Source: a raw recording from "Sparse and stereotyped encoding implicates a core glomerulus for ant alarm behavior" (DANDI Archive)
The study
The authors image odour-evoked calcium signals in the antennal lobe, the first smell centre of the brain, in living clonal raider ants (Ooceraea biroi). They ask how alarm pheromones are represented across its glomeruli and how alike this is between individuals.

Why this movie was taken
It is one of many recordings in which different ants receive an alarm pheromone, a general odorant or paraffin oil (negative control). Here a worker 97-104 days into adulthood receives the alarm pheromone 6-methyl-5-hepten-2-one (48%) from 2.3 to 7.3 s. Olfactory sensory neurons express GCaMP6s (ObirOrco-QF2, 15xQUAS-GCaMP6s; ie1-DsRed is also carried), which brightens as calcium rises. Two-photon imaging of the right lobe; up is lateral and right anterior, though the picture may be rotated or mirrored. Left panel: fluorescence, dim planes brightened. Right panel: largest dF/F among planes against the first two volumes, 0% or less (black) to +280% (white); falls are not shown. Each frame is a maximum projection of 8 of 33 planes, 15 µm apart (35-140 µm deep), so depth is lost. 40 volumes, about 1.2 s apart, 0-47.18 s; 0.385 µm per pixel. Sideways shifts were corrected; remaining movement, depth drift and bleaching can mimic or hide changes.

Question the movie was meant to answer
Does calcium in the sensory axons change around this odour pulse, and if so where, when and for how long?

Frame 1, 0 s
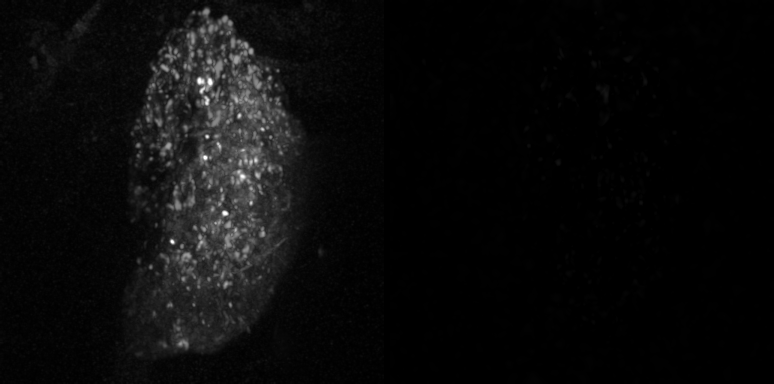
The antennal lobe is at rest, about two seconds before the pheromone valve opens. The signal comes from olfactory sensory neurons, whose cell bodies sit in the antenna and whose axons run into the lobe and end in glomeruli. In insects generally, neurons carrying the same odorant receptor converge on a shared glomerulus, and clonal raider ants have roughly 500 of them (PMC11265976). When an odorant opens the receptor-Orco channels, the neurons fire, and calcium enters their axon terminals to drive transmitter release onto projection neurons and local interneurons, which are not labelled here. GCaMP6s therefore reports the input to the lobe, and the pulse of 6-methyl-5-hepten-2-one will test whether that input rises broadly or in only a few glomeruli.

Resting GCaMP6s already outlines the elongated lobe, with densely packed grains that are probably axon swellings and terminals, coarser toward its lateral end and finer and more diffuse medially. A few very bright spots could reflect high expression, high resting calcium or autofluorescence, so brightness alone does not identify active axons. The dF/F map is almost empty, with only faint scattered specks and no glomerulus-sized patch. This is expected, because this volume is part of its own baseline; it cannot rule out steady ongoing firing.

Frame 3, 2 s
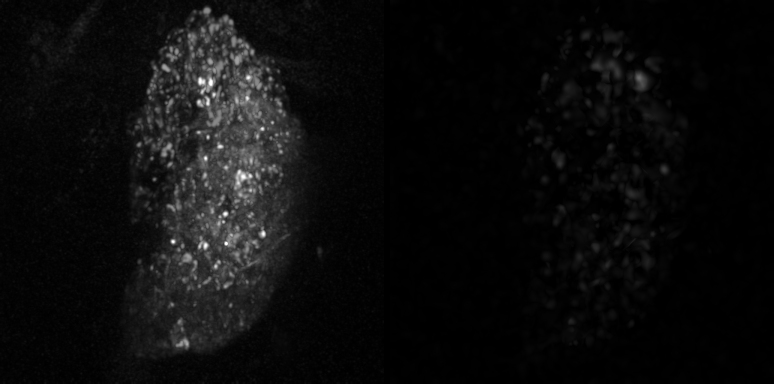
The pheromone valve has just opened, and the sensory axons show at most the first hint of a response. Calcium signal was flat through about 1 s. The volume near 2.4 s now has weak, scattered dF/F across most of the lobe, plus one stronger, rounded patch near the lateral end, on the anterior side. That patch is a candidate for a glomerulus whose axons are starting to fire, because a convergent receptor type should brighten as a compact unit.

Much of the rest is probably tissue movement. The raw grains have changed pattern, with some bright swellings appearing and others fading side by side, as expected if the brain shifted slightly in depth. This is also the first volume outside the baseline, so any such shift now counts as a rise. Odour must still reach the antenna and GCaMP6s rises over hundreds of milliseconds, so a true response should strengthen and keep its place in the next volumes, whereas a movement artefact should flicker or relocate.

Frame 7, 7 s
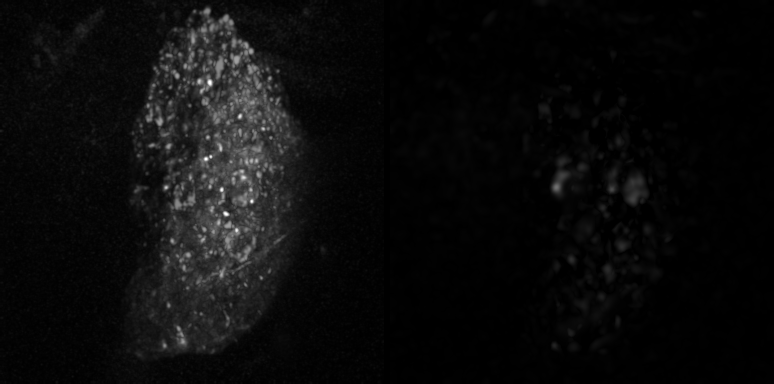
The first probable odour response appears only at the end of the pulse, as calcium starts to rise in sensory axons at the lobe's posterior edge, midway along its length. That patch stayed below about 40% dF/F through 6 s and reaches about 110% near 7.3 s, as the valve closes. It sits on a bright swelling beside an oval glomerular outline that was already visible at rest.

The lateral, anterior patch is not a convincing glomerular response: it faded at about 3.6 s, returned near 4.8 s and weakened again by 6 s, without building up as sustained calcium entry under continuous odour should. Earlier I called it a candidate; this flicker now fits small depth shifts better.

A weaker patch on the anterior side, about 60% dF/F, coincides with a ring-like outline newly visible in the raw signal, plausibly a glomerulus with axon terminals around its rim. Because grains across the whole lobe change together and the bright lateral cluster dims, the brain has also moved in depth, and this anterior patch may be only a different section through that glomerulus. The same shift could contribute to the posterior patch. An onset five seconds after the valve opened is slow for receptor neurons, but odour may take seconds to travel to the antenna; a closely related setup from the same group redirected stimulus air with a 3 s delay (PMC11265976), and whether the labelled times already include this is unknown.

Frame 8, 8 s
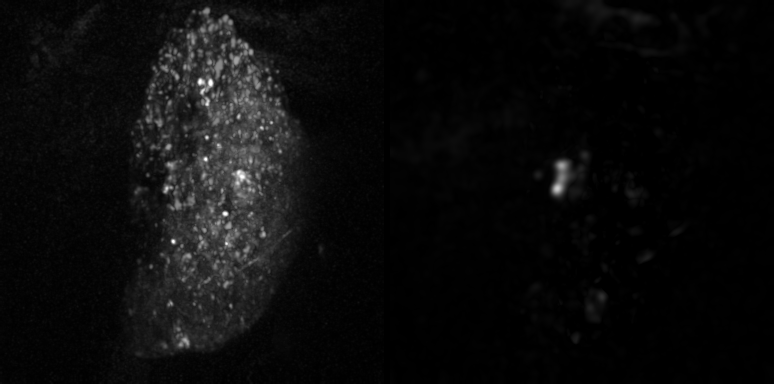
Two small groups of sensory axons are now probably responding, about a second after the pheromone valve closed. The patch near the lobe's posterior edge, midway along its length, has kept its place and strengthened into two bright spots joined by a bridge, near 200% dF/F. A fainter, glomerulus-sized patch, about 40%, has appeared toward the medial end. The anterior patch has almost vanished and its ring-like outline has given way to the compact cluster of swellings seen before, so its brief brightness was probably a different section brought in by movement.

Scattered specks elsewhere have faded and the bright lateral cluster is back, as if the brain had settled near its baseline depth. A rise that grows while movement signals shrink is better explained by calcium entering axon terminals.

The two posterior spots could be neighbouring glomeruli or two parts of one, which this projection cannot separate. Slow odour delivery, lingering odour or GCaMP6s lag might explain the late rise, but a local depth shift remains possible until the signal persists.

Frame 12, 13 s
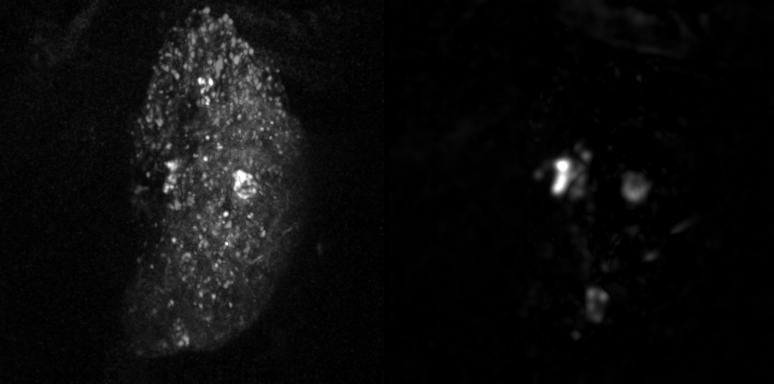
Sensory axons in a few separate glomeruli are now probably loading with calcium, and the input is still rising six seconds after the valve closed. The posterior pair strengthened in place and merged into one bright bar, whose core reaches the top of the dF/F scale at about 12–13 s, with weaker neighbours beside it. The medial patch, faint at 8 s, grew until about 11–12 s and then levelled off. The anterior patch rose from about 10 s into a rounded, glomerulus-sized unit, where raw GCaMP6s shows a cluster of bright swellings.

Most of the lobe stays dark in dF/F, so the pheromone probably drives a sparse set of receptor types, as other alarm pheromones do in this species (PMC11265976). GCaMP6s decay alone would give a falling signal, so these axons are probably still firing, perhaps to odour that arrived late or lingers near the antenna. Some grains and fibres changed in the last volume, so a small depth shift may exaggerate the final anterior step, though not the gradual growth before it.

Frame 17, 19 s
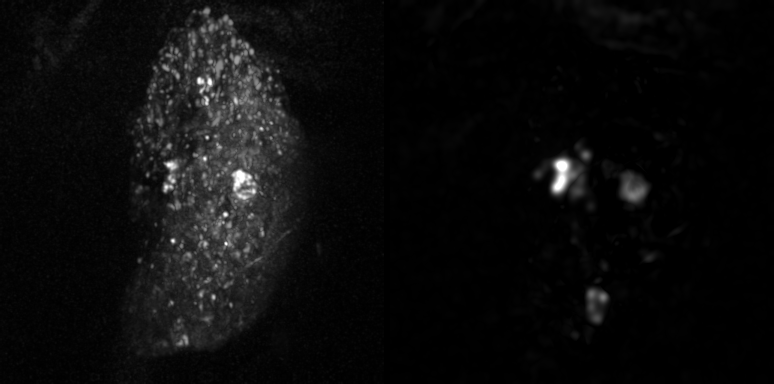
Calcium input has stopped visibly rising and is now holding in the same few glomeruli, nearly 12 s after the valve closed. The posterior bar and its weaker neighbours stay almost constant, though the core of the bar sits at the top of the dF/F scale, where changes in the most active axons are hidden. No new glomerulus-sized unit joins, so the response remains sparse.

GCaMP6s typically loses much of its signal within a few seconds once calcium falls. A six-second plateau therefore suggests that these axons are still firing or clearing calcium slowly. Lingering pheromone at the antenna is a plausible cause, but a lasting depth offset from baseline could also contribute.

The anterior glomerulus brightens near 15 s, weakens from 16 to 18 s and partly recovers at 19 s, while the medial one does roughly the opposite. Stray fibres and specks fade and return with the anterior signal, so these swings are probably small depth shifts, not separate bursts of firing. The medial glomerulus keeps several brighter spots around a dimmer centre, consistent with terminals concentrated near its rim.

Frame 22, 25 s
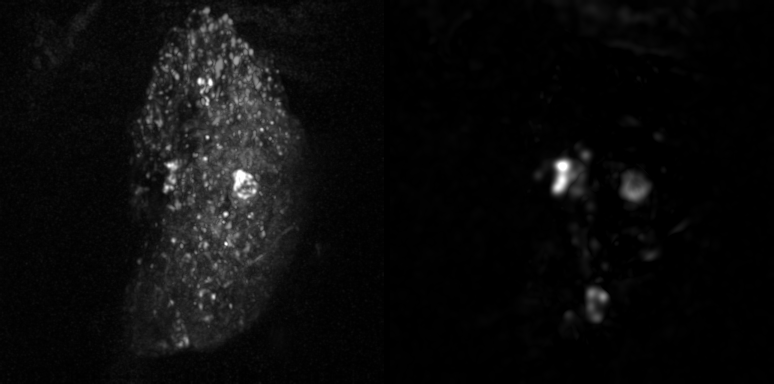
The same few glomeruli are still holding raised calcium almost 18 s after the valve closed, with at most a slight decline in the posterior bar, whose core remains at the top of the scale. Its axons keep the strongest signal, and its weaker neighbours remain in place without any wider recruitment. The bar stays nearly steady while movement-sensitive specks come and go, so a lasting depth offset is a poorer explanation for it than continued calcium entry or slow clearance. Pheromone lingering at the antenna could sustain firing, but the recording cannot separate these.

The anterior glomerulus dips near 21 s, strengthens at 22–24 s and falls back by 25 s, while the medial one weakens slightly and then recovers. A diffuse streak between the posterior and medial sites appears and fades over the same period. Such opposite, reversible swings again fit small depth shifts better than new firing. A small spot beside the medial glomerulus appears at 23 s with the same shift and has only partly faded by 25 s, so it is not yet a convincing additional responder.

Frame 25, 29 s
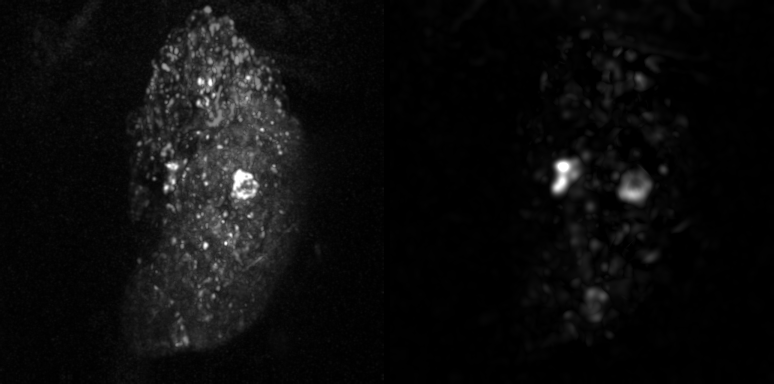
The same glomeruli still hold raised calcium about 22 s after the valve closed, and the end of this interval tests the signal against movement. Through 28 s the posterior bar, anterior glomerulus and medial glomerulus were nearly constant. At 29 s faint dF/F specks spread over the whole lobe, after a slight start at 28 s, while curled outlines, probably axon bundles or glomerular rims, appear in the raw signal laterally. Such an abrupt, lobe-wide change of grain pattern is better explained by the brain shifting in depth than by new axons firing.

The new grain pattern closely resembles that at about 5 s, before any of the three sites had risen, so the lobe has returned to a depth already sampled without the response. At that depth the bar, anterior and medial sites then averaged about 7, 10 and 6% dF/F; now they average about 130, 80 and 40%. Depth alone therefore cannot explain the signal: axons at all three sites really hold raised calcium.

The summed signal of the posterior bar barely changes through the shift, though its lateral half gains. The medial glomerulus dims and the anterior one brightens, now as a rim around a darker centre that matches its ring of bright swellings. Both steps accompany the shift, so neither shows that calcium is clearing or that firing has resumed. The bar's weaker neighbours also rearrange, so they are less secure responders.

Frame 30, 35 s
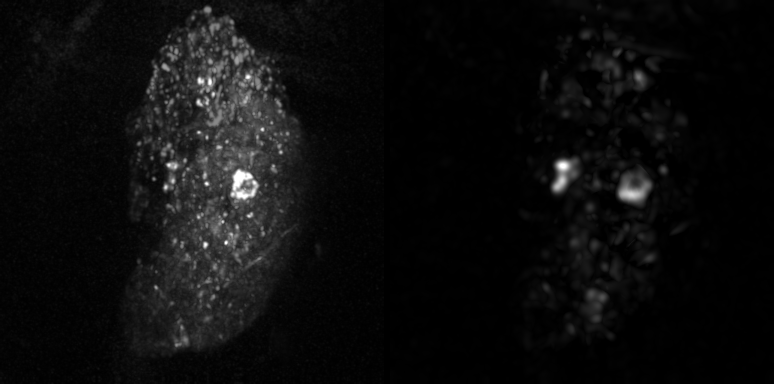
Calcium is probably beginning to clear from the posterior axons, about 28 s after the valve closed, while the anterior glomerulus holds its level. The posterior bar dims gradually from about 30 s, losing nearly 30% of its mean dF/F by 35 s in both halves, and the part of its lateral spot at the top of the scale shrinks. The anterior glomerulus brightens early in the interval, then stays steady as a rim that is strongest on its medial side, matching the ring of swellings in raw GCaMP6s. Bleaching should lower both, so it poorly explains this difference. Perhaps the receptor types differ in how long they fire to residual pheromone, or in calcium clearance.

The faint specks that spread across the lobe at 29 s mostly persist in the same places, so the brain has probably settled at its new depth rather than recruiting many weak responders. Because that depth is now steady, the contrast between the posterior fall and the anterior plateau is hard to put down to movement, although slow drift could contribute a little. The medial glomerulus remains weakly raised, fading slightly at most.

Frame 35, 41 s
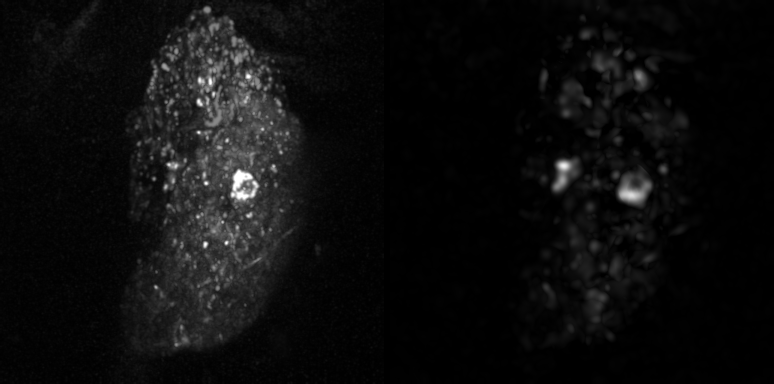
Calcium is probably still clearing slowly from the posterior axons, about 34 s after the valve closed, but little else changes. The decline is now uneven: the medial half of the posterior bar loses nearly another 30% of its dF/F while its lateral spot falls by only about a tenth and stays bright. This could mean that two neighbouring receptor types are merged in the bar and recover at different rates, though one glomerulus drifting slightly in depth would look similar.

The anterior glomerulus holds its level and its rim pattern, with the raw ring of swellings almost unchanged. Its axons therefore probably keep raised calcium, since the lobe has stayed at nearly one depth since 29 s. The medial glomerulus stays faint. Weak specks across the lobe remain largely in place, and a dim patch in the lateral, posterior part is marginally clearer, too little and too diffuse to count as a new responder.

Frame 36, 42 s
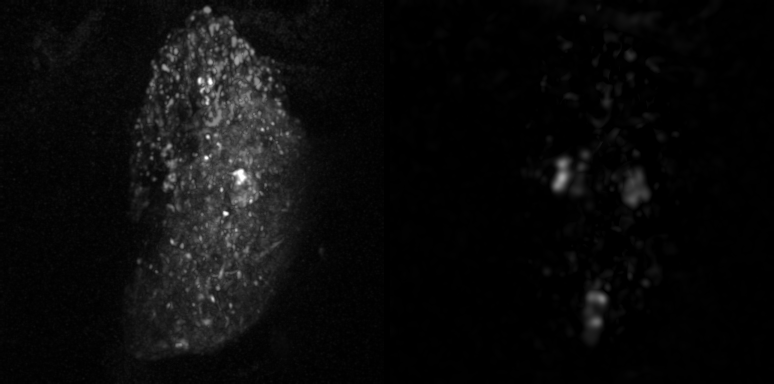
The brain has probably moved part of the way back toward its baseline depth, and calcium is still raised in all three sites about 35 s after the valve closed. The whole lobe changes within one volume: the scattered specks fade, the raw grains rearrange, and the anterior ring of swellings becomes a compact bright cluster beside a fainter patch. Such a step is too abrupt and widespread for calcium clearance.

The medial glomerulus regains its bright spots and dimmer centre, so its axons had probably stayed loaded while lying partly outside the sampled planes. The anterior glomerulus dims to an even patch, so its apparent strength depends on which section is sampled, and neither view alone gives its true level. In the posterior bar the medial half is now the brighter one, which undercuts my idea of two receptor types recovering at different rates.

The grain pattern now most resembles that near 3.6 s, before the response, when all three sites were near zero; the bar now averages about 60% and the other two about 40%. The bar remains clear but below its earlier level at the top of the scale, consistent with slow clearance, though bleaching or depth could contribute.

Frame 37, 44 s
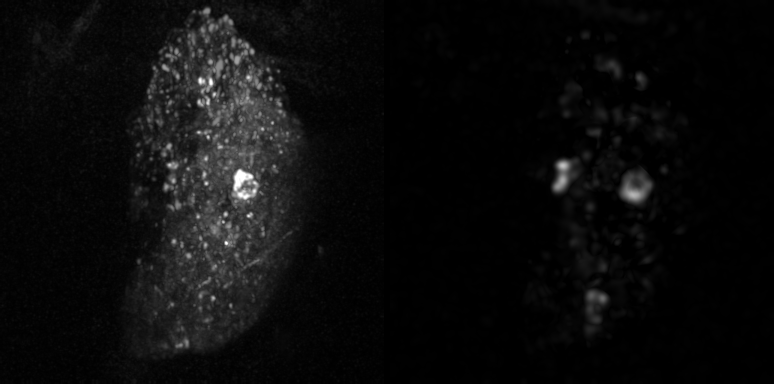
The brain has probably shifted in depth again, and the same three sites still carry raised calcium about 36 s after the valve closed. The anterior glomerulus changes within one volume from an even patch to a brighter closed ring around a dim centre, matched by a bright ring of swellings in raw GCaMP6s. Because a long fibre appears and grains rearrange across the lobe at the same time, this is better read as a different section through its rim terminals than as renewed firing.

The posterior bar stays clear, but its lateral spot regains strength, so the balance between its halves follows depth more than calcium. The medial glomerulus weakens, probably for the same reason. Some soft patches seen before 42 s, including two near the lateral end, return more faintly; coming and going with the shifts, they are not convincing late responders.

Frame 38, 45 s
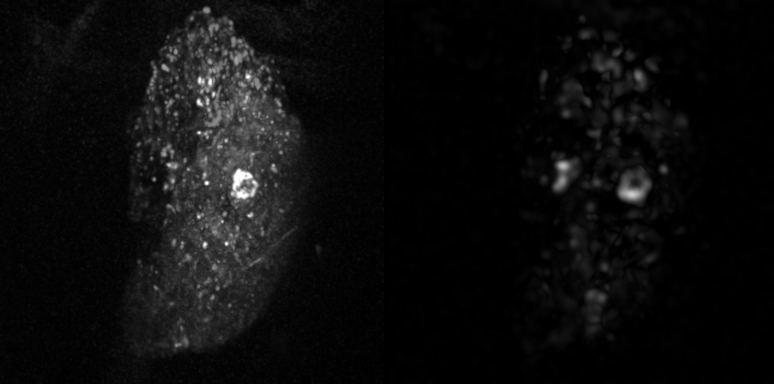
The brain is probably still moving in depth, and the three responding sites keep raised calcium about 38 s after the pheromone valve closed. Faint dF/F specks reappear over most of the lobe, densest laterally, while a curled outline returns among the lateral axons in raw GCaMP6s. This resembles the shift at 29 s, so the brain has perhaps gone back toward that depth; many receptor types starting to fire together so late is much less likely.

The anterior glomerulus strengthens slightly, mainly on the medial side of its rim, and its ring of bright swellings looks more complete. The rise comes with the lobe-wide shift, so it does not show renewed firing. The posterior bar keeps its two-lobed shape but dims slightly, and the medial glomerulus weakens a little; slow calcium clearance and the new depth could both contribute. The two soft lateral patches stay in place, but surrounding specks rise with them, so they remain unconvincing responders.

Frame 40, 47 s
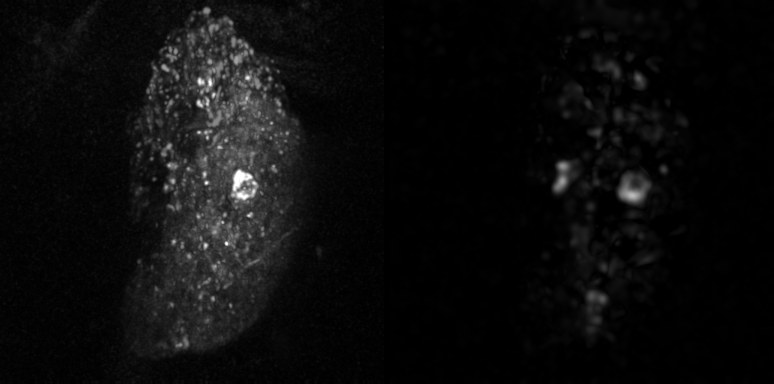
The three responding groups of sensory axons still hold raised calcium as the recording ends, about 40 s after the valve closed, so their return to rest is not captured. The posterior bar keeps its two lobes and the anterior glomerulus its rim, both slightly dimmer by the last volume, while the medial glomerulus stays weakly raised. Slow calcium clearance could explain the dimming, but specks along the posterior and lateral margins also fade in that volume as raw grains rearrange, so a small depth shift could too. The bar's weak posterior neighbours vanish in the same step, which makes them still less convincing responders.

Overall, 6-methyl-5-hepten-2-one was probably followed by a sparse input, clear only from the end of the pulse and lasting tens of seconds. The anterior and medial glomeruli are the better supported odour responders, because both also rise in a second trial of this odour in the same ant. The posterior bar gives the largest rise here and survives the depth shifts, but in that other trial its axons were already bright beforehand and did not clearly rise, so their link to the odour is less sure. Lingering odour with continued firing, or slow calcium clearance in these axons, could sustain the signal; a glomerulus driven by 4-methyl-3-heptanone in the same ant fell to about a tenth of its peak by 47 s, so GCaMP6s itself is not the limit. A paraffin oil trial would test how much is odour-driven.

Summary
In the antennal lobe, axons of olfactory sensory neurons end in glomeruli, each thought to collect neurons that share a receptor. Calcium entering these terminals drives transmitter release, so GCaMP6s reports the input to the lobe. The axons were at rest at 0 s and gave no convincing response through most of the pulse. A posterior pair of spots began to brighten near 7.3 s, as the valve closed, and was clearer by 8 s, when a medial glomerulus also appeared faintly. By 13 s the pair had merged into a bar and an anterior glomerulus had joined. Input then held in these three sites while most of the lobe showed no comparable rise. The posterior bar dimmed slowly from about 30 s, but all three sites remained raised at 47 s. Lingering odour with continued firing, or slow calcium clearance, could explain this persistence. Lobe-wide changes in grain pattern near 29, 42, 44 and 45 s were probably depth shifts; they altered the apparent strength of individual sites without abolishing them. The depth reached at 29 s had already been sampled near 5 s, before the response, when all three sites averaged 10% dF/F or less, so depth alone cannot explain the rises.

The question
The movie answers this partly. Calcium rises in sensory axons at three sites: a posterior bar, an anterior glomerulus and a weaker medial one. The frame at 0 s shows no such signal, 8 s shows the posterior onset with a faint medial patch, and 29, 42 and 47 s show all three. The rise became clear only around or after valve closure, grew until about 13 s and outlasted the recording, so its full duration is unknown. The late onset may reflect delivery, since a closely related setup redirected stimulus air with a 3 s delay (PMC11265976). In a second trial of this odour in the same ant, the anterior and medial glomeruli also rose late and stayed raised to the end. The posterior axons did not clearly rise there, but were already bright before the odour, so their link to the odour is less certain. Two other ants given this odour show a sustained or recurring anterior patch in a similar place, amid strong movement. Without a paraffin oil trial the movie cannot prove that the pheromone caused the rise, and projection prevents exact glomerulus counts.

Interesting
1. Axon calcium stays raised for about 40 s after the pulse, whereas a glomerulus driven by 4-methyl-3-heptanone in the same ant fell to half its peak by about 28 s and to a tenth by 47 s. GCaMP6s can therefore fall within such a recording, and the persistence may belong to this odour or these receptors. Prolonged input could keep an alarmed ant alert, or odour may simply linger. I am fairly sure of the persistence, unsure of its cause. A photoionisation detector at the antenna, longer recordings and antennal electrophysiology would separate these.

2. The anterior glomerulus appears as a ring of bright swellings around a dim centre (29 and 47 s). In honeybees, sensory axons branch mainly in the outer region of glomeruli (PMC4148592), and the same may hold here, leaving the core to other neurons. I am moderately sure of the ring, but its shape varies with depth. Finer z-stacks with synaptic and projection neuron labels would test this.

3. The posterior bar rises before the anterior glomerulus, and between 29 and 41 s loses over 40% of its dF/F at nearly constant depth while the anterior one holds. Receptor types might differ in sensitivity, adaptation or calcium clearance. I am moderately confident in the difference, less in its cause, because the bar's peak is clipped and the posterior axons behaved differently in the other trial. Dilution series, repeated trials and full-volume motion correction would test it.

